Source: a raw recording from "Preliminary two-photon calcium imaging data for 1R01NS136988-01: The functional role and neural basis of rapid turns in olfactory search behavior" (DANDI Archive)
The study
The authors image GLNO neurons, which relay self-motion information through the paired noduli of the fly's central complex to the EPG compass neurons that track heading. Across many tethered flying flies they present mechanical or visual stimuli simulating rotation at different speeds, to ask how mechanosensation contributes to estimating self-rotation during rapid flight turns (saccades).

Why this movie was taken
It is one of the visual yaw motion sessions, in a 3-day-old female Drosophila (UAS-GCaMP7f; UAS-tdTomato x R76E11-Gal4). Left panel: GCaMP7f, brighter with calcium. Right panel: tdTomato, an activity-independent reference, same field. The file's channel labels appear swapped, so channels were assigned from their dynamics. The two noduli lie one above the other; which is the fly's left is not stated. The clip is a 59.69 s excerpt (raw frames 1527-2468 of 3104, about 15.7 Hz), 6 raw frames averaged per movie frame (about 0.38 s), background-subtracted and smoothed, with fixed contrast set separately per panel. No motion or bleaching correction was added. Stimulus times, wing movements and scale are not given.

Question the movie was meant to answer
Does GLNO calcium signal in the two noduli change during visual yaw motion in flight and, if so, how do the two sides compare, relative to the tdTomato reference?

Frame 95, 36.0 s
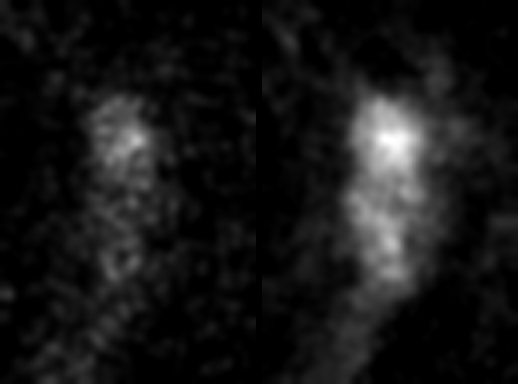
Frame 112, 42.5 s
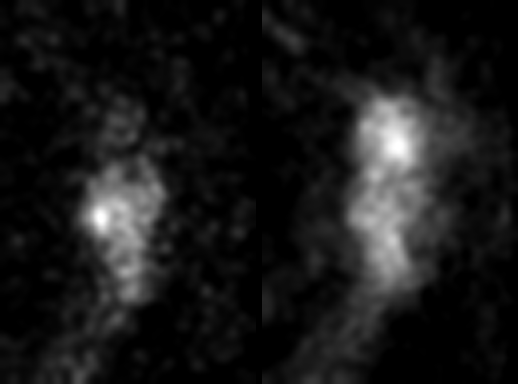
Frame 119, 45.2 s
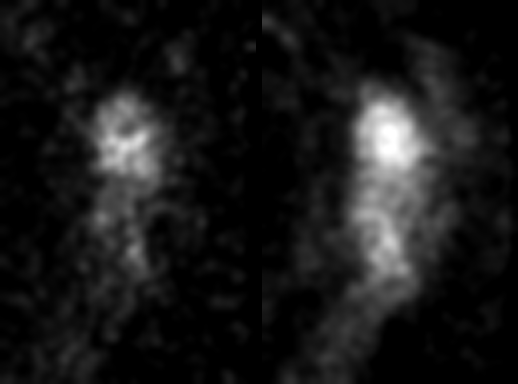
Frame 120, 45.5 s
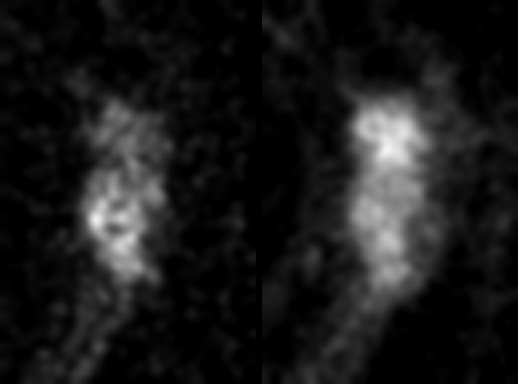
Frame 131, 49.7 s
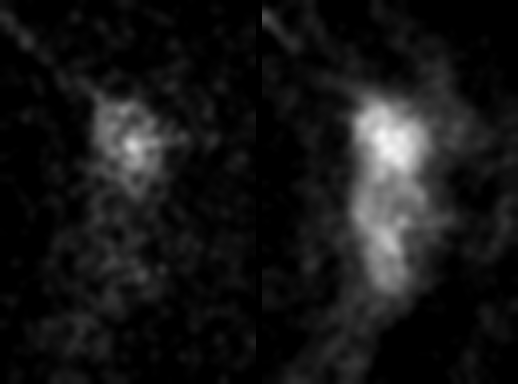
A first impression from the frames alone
A multi-step sequence of side switches appears to run twice, about 12 s apart. Seen in frames and notes: the order is lower bout, weak balance, moderate upper lead, step up to a strong upper bout, direct swing to lower, weak balance, abrupt upper burst, then lower again. It occurs at about 35.2-45.5 s and again at about 48.2-58.2 s. Matching steps are 36.0 and 48.6 s (moderate upper), 37.9 and 50.5 s (strong upper), 42.1 and 54.3 s (lower), 45.2 and 57.0 s (abrupt upper), so offsets are about 12-13 s. The steps do not match exactly: the upper burst lasts about 0.4 s the first time and about 1 s the second. Inference: a repeating or quasi-periodic visual motion program would do this, and comparing the repeats would separate stimulus-locked calcium from trial-to-trial turn attempts. The notes treat the bouts as irregular and do not report this repeat. With only two cycles, chance is a real alternative.

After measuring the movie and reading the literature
Turn-sensing neurons swap sides on a 12.6-second clock
In five of five visual-motion sessions from four tethered flies, calcium in the two sides' turn-sensing terminals alternated on nearly the same 12.6-second cycle, most likely because the visual stimulus repeated, although the stimulus record was not available to prove it.

GLNO neurons carry self-motion signals into the paired noduli, where they contact the PEN cells that shift the fly's compass. The first reader noticed a side-switching sequence that seemed to run twice, about 12 s apart, and suggested a repeated stimulus.

What could not be tested comes first: there is no stimulus or wing record, and only a third of each session, so the cause is inferred.

The repeat is real and longer than claimed. In this movie the upper-minus-lower GCaMP signal autocorrelates at 12.6, 25.2 and 37.5 s with r about 0.6 each time. The part before 35 s shows the same period, less strongly (0.51). Shuffling bout order while keeping alternation gives p=0.0005. Adjacent noduli move oppositely, background and red residual are flat, and no frames are duplicated. Six-frame averaging can blur fast steps but cannot make this cycle.

The same period appears in 5 of 5 visual-yaw sessions from 4 flies, 12.45-12.65 s, including one with another frame rate. It is absent in the one mechanosensory session, which has a period of about 4.8 s. Counted from the start of each raw recording, the cycle also has nearly the same phase in the five sessions, within 2.0 s (p=0.006 with the period allowed to vary; 0.011-0.035 using one session per fly). An internal rhythm would not be expected to follow the file clock across animals. A repeating visual program is thus the committed explanation, at about 96%. Whether vision acts directly or through steering is open.

The sequence is less fixed than the cycle. The upper lead at phase 1.5-3.2 s and the lower lead at 8.2-9.8 s occur in 5 of 5 cycles, but the reader's mid-cycle upper burst occurs in 3 of 5. After chance correction, 61% of the variance here is phase-locked, and 57-83% across the five sessions. Switch-time jitter explains only 4-11% of the rest. Variability depends on phase in 4 of 5 sessions, not in sub-30, and half-cycle mirror symmetry is weak in sub-18. Calling the variable bouts self-generated turns is untested.

The nearest opened paper, PMC5440168, shows mirror-symmetric nodulus signals in P-EN cells of walking flies; locust nodulus cells are tuned to yaw direction (PMC10175609), and the connectome places GLNO upstream of PEN (PMC9477501). I found no printed GLNO imaging in flight, and the record says its paper does not yet exist. What is left as new is the cell type and setting, not the principle: an expected stimulus-locked response whose cycle length is recovered here.

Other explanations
1) Chance repeat of irregular bouts: about 1%. Bout-shuffle p<=0.002 in 5 of 5 visual movies. For it: nothing, apart from imperfect step matching. 2) Intrinsic circuit or turning rhythm: about 2%. Against: a shared period in 4 flies and a shared phase from file start, and another period in the mechanosensory session. For it: the phase spread of 2.0 s is not zero, and the drop-one p of 0.035 is modest. 3) Imaging, display light or processing artefact: about 1%. Against: antiphase noduli, flat background, no duplicates, and the same period in sub-18, whose movie frame interval is 0.459 s rather than 0.383 s, so sampling alias is unlikely. 4) Steering locked to the stimulus (motor signal) rather than vision itself: compatible with all data; it competes over route, not clock; about 30% as a main contributor, a judgement. 5) Jitter of switch times explains the variable part: little support; letting each cycle shift by up to 1.2 s removes only 4-11% of the residual. 6) Variable responses to weak or slow stimulus segments, or stimulus segments that vary between cycles: open.

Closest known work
Nearest: PMC5440168 (Turner-Evans 2017, opened at passages). P-EN calcium in the paired noduli follows turn direction and rotational velocity in walking flies. Same: paired noduli, mirror-symmetric turn signals. Differs: P-EN (targets of GLNO), walking in darkness. PMC10175609 (locust 2023, opened at passages): columnar nodulus neurons tuned to direction of simulated yaw; GLNO-type (TN) neurons proposed as asymmetric input. Same: opposed yaw responses. Differs: locust, electrophysiology, columnar cells. PMC9477501 (connectome 2021, opened at GLNO passages): 4 GLNO neurons input to PEN; anatomy only. PMC7793622 (2020, opened at passages): LNa nodulus inputs tuned to airflow direction; a sister type and another modality. PMC6283239 (nodulus neuron catalogue, not opened, seen as search result). Left as new: opposed, cycle-locked signals in GLNO itself during tethered flight, and the 12.6 s cycle length of this undocumented protocol.

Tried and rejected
Only two cycles: rejected, the whole clip cycles. Channel, motion, display-light and splicing artefacts: rejected. Switch-time jitter as the main source of variability: not supported. Template matching with free shift and sign was weak because it allowed 48 choices; replaced by a fixed alignment from file start. Measurements against the reading: the mid-cycle burst is in only 3 of 5 cycles; the part before 35 s repeats less well (0.51); one cycle of this movie matches the others at only 0.66 and one in sub-19 at 0.55; half-cycle mirror symmetry holds in 4 of 5 sessions (r -0.87 to -0.96) but is weak in sub-18 (-0.42); variability is not phase-dependent in sub-30 (p=0.15). Averaging and excerpting: six raw frames (0.38 s) are averaged, which could blur or hide fast events and the reader's 'abrupt' step times, but a three-cycle 12.6 s repeat could not come from it; no z-projection is stated. Only about 60 of 198 s (942 of 3104 raw frames) is supplied, so persistence through the session is untested. First shuffle script failed, fixed in a check.

